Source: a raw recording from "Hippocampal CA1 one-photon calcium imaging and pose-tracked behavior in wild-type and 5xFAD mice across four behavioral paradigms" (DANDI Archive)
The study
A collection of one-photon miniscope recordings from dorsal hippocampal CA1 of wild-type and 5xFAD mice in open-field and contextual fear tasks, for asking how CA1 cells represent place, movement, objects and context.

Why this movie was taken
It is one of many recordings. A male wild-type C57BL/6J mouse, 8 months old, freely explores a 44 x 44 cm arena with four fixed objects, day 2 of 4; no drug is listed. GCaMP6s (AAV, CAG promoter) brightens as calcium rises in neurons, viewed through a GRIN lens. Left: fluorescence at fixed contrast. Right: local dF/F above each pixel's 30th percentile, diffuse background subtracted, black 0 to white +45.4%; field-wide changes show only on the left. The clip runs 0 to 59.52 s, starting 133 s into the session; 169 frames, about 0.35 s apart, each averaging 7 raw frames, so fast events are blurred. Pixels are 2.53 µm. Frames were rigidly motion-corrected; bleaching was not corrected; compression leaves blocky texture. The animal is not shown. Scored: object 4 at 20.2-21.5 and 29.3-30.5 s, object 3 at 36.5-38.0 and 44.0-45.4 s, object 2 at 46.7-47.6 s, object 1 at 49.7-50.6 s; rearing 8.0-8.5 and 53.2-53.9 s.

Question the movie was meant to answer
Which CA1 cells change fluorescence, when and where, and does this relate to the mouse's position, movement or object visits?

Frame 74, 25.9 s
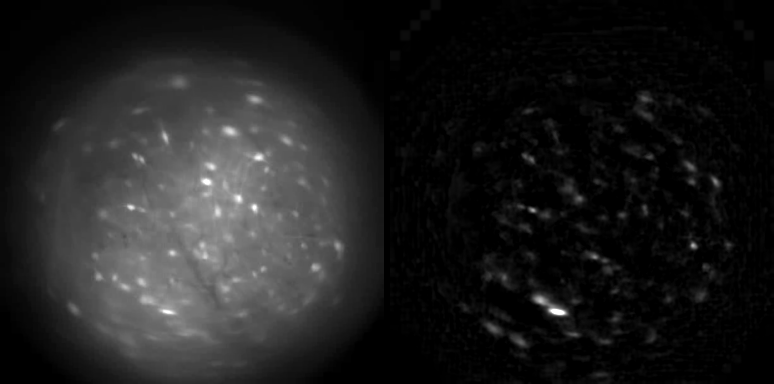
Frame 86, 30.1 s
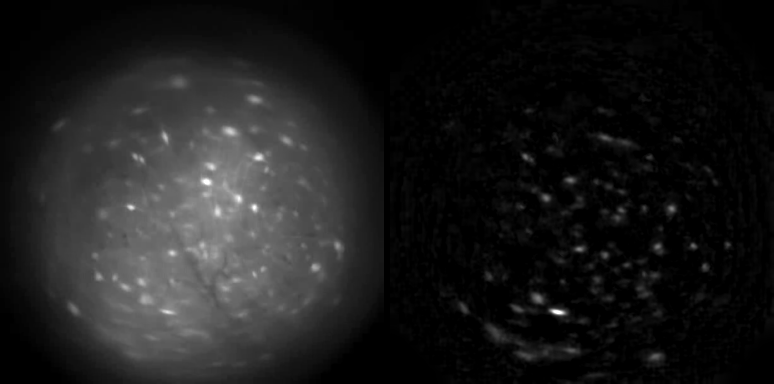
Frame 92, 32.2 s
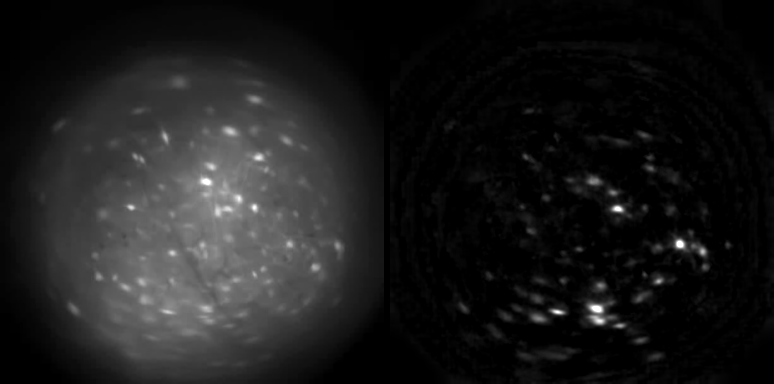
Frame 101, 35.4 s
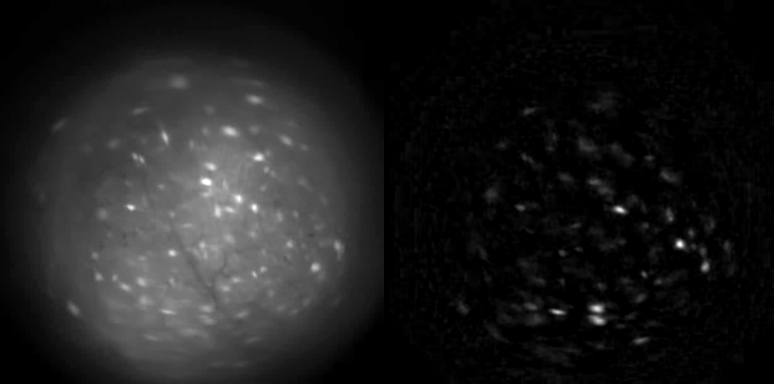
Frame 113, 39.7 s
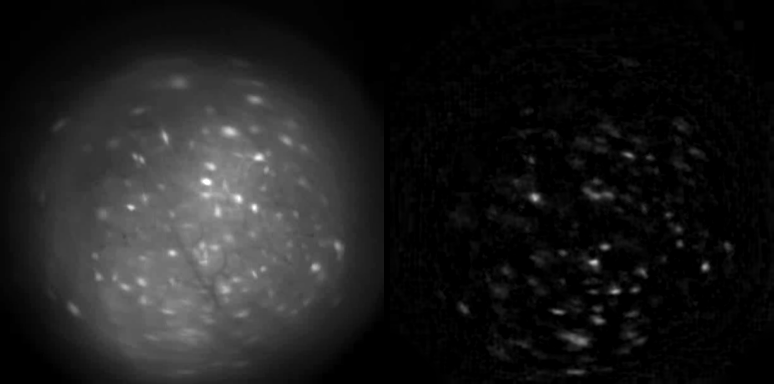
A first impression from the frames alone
Distant CA1 neurons fire within about a second of each other, just after object contact in a slow stretch, then decay independently. Seen: the rim neuron starts at 31.2 s. The central cell and the pair follow by 31.5 s, and all are bright by 31.9-32.2 s, in raw fluorescence too. Contact with object 4 had ended at 30.5 s, and mean speed was only about 2 cm/s. The summary reports tighter alignment than chance. The vessel branches blur over the same second, but the cells differ in onset and later decay, which focus alone would not give. Inference: either a shared place on leaving the corner or an internally generated, ripple-like burst after the object was sampled.

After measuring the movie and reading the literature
Scattered CA1 neurons brighten within one second
Once in a one-minute clip, 12 of 162 measured spots in a mouse's hippocampus, most of them clear nerve cells, switched on within about a second and stayed bright for seconds; the activity is real, but nothing ties it to the object visit that had just ended, and its cause was not established.

What failed comes first. No test here identifies the cause. A general response to leaving a corner is not supported: 0 of 12 participating sites had an onset within 2 s of any of six other corner exits. Co-firing of these sites elsewhere, which I first took as support, was their shared decay after the event and disappears when it is left out (r = 0.005, p = 0.48). Position, heading, field potentials and unaveraged frames were not available.

The reader saw something real. Between 31.2 and 32.2 s, 12 of 162 sites rise, fewer independent cells once neighbours are merged (7-11). A right-side cell, a central cell and two adjacent cells below the vessel peak at 0.38-0.60, against noise of about 0.01, and are plain in the raw panel. Shifts are at most 0.15 px, eleven sites rise and one falls, and the field dims. One dark structure beside the pair loses contrast, so local blur is not fully excluded there.

The timing is loose. The four named cells half-rise within 0.16 s, less than a frame, but ten measured sites run from 31.35 to 32.04 s. In frame 90 the earliest has reached 83% of its peak while three others are at 8% or less. One ripple-length burst cannot have started all of them; a train could have. Averaging seven raw frames blurs finer timing and could make separate onsets look aligned, but it could not create the rises. The 60 s excerpt hides whether the event recurs.

By number of onsets it is not unusual (p = 0.23 or higher). Weighted by amplitude it is the strongest moment of the clip, p from below 0.001 to about 0.04 as merging widens. It is a few large transients close together.

The object link fails. Onsets in the two seconds after six contacts are 10, 12, 10, 10, 7 and 10 against 8.45 expected; 2 of 19 contacts in other mice stand high. The named cells were silent at the earlier visit to the same object. Onset bears no relation to distance or direction. Count-significant clusters appear in 2 of 5 other movies, one while running and one while slowing.

I read it as ordinary second-scale co-activity, about 60%, with chance overlap at 20%. The place or behaviour link is inference from one coincidence with leaving a corner (31.1 s). One-second CA1 coactivity in freely moving mice is published (PMC10842170), as is scattered anatomy of similarly tuned cells (PMC12933062). Nothing is left as new. No source paper was found.

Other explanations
1. Chance overlap of independent large transients: about 20%. For: count p = 0.23-1.0; no co-firing of these sites outside the event. Against: amplitude-weighted p from <0.001 to about 0.04.
2. Internally generated, ripple-like burst or train: about 13%. For: low speed; the four named cells are within one frame; no recurrence on other corner exits. Against a single burst: about 0.7 s spread over the whole set, 83% versus 8% or less in one frame, and slow rises; no motionless bout scored. A train is not excluded; it needs field potentials. The method can register one-frame alignment (H03, 40.7 s, 11 sites, IQR 0.04 s), but a few sites fall there, so it may be a focus step and is an imperfect positive control.
3. Response to having sampled object 4: about 5%. Against: no rise after the other contacts; named cells silent at 20.2-21.5 s; only (325,230) rises a little afterwards, 0.07.
4. Focus or motion artefact: about 2%. For: contrast drop beside the pair. Against: shifts at most 0.15 px, one-sided discrete cells, field dimming. Optical bleed-through may inflate neighbouring sites.

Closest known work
Nearest: PMC10842170 (opened, passages): freely moving mice, CA1 GCaMP6f, miniscope; cell-pair coactivity at 1 s resolution is structured and partly persists after removing place tuning. Same: region, method, time scale. Differs: statistics over weeks, not one event near an object. Left as new: nothing beyond one uncaused instance.
PMC12933062 (opened, passages): freely moving two-photon CA1; tuning of place and object cells unrelated to anatomical position. Same: scattered cells can share tuning. Differs: tuning, not event timing.
PMC12517686 (opened, passages): voltage imaging; ensembles of about 40% of CA1 cells in about 25 ms windows outside contralateral ripples. Differs: far faster than can be resolved here.
PMC8775446 (opened, passages): CA1 miniscope, fast place-cell formation; circular track, no objects.
PMC11501041 and PMC13400744 (not opened, abstracts): synchrony and place coding in awake immobility, head-fixed.

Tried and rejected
Co-firing of the event sites outside the event: first found p = 0.001, withdrawn as shared decay. General corner-exit, wall-entry and corner-entry response: 0 to 2 of 12 sites elsewhere. Synchrony by onset count in 1-4 frame windows: not unusual. Slow versus fast epochs: 1.39 vs 1.53 onsets per frame in main. Post-contact rate: no excess. Travelling wave or gradient: none. Residual shift, sharpness, vessel contrast. Same-mouse, nearly immobile day-4 movie: no significant cluster after merging (unmerged count p = 0.04).

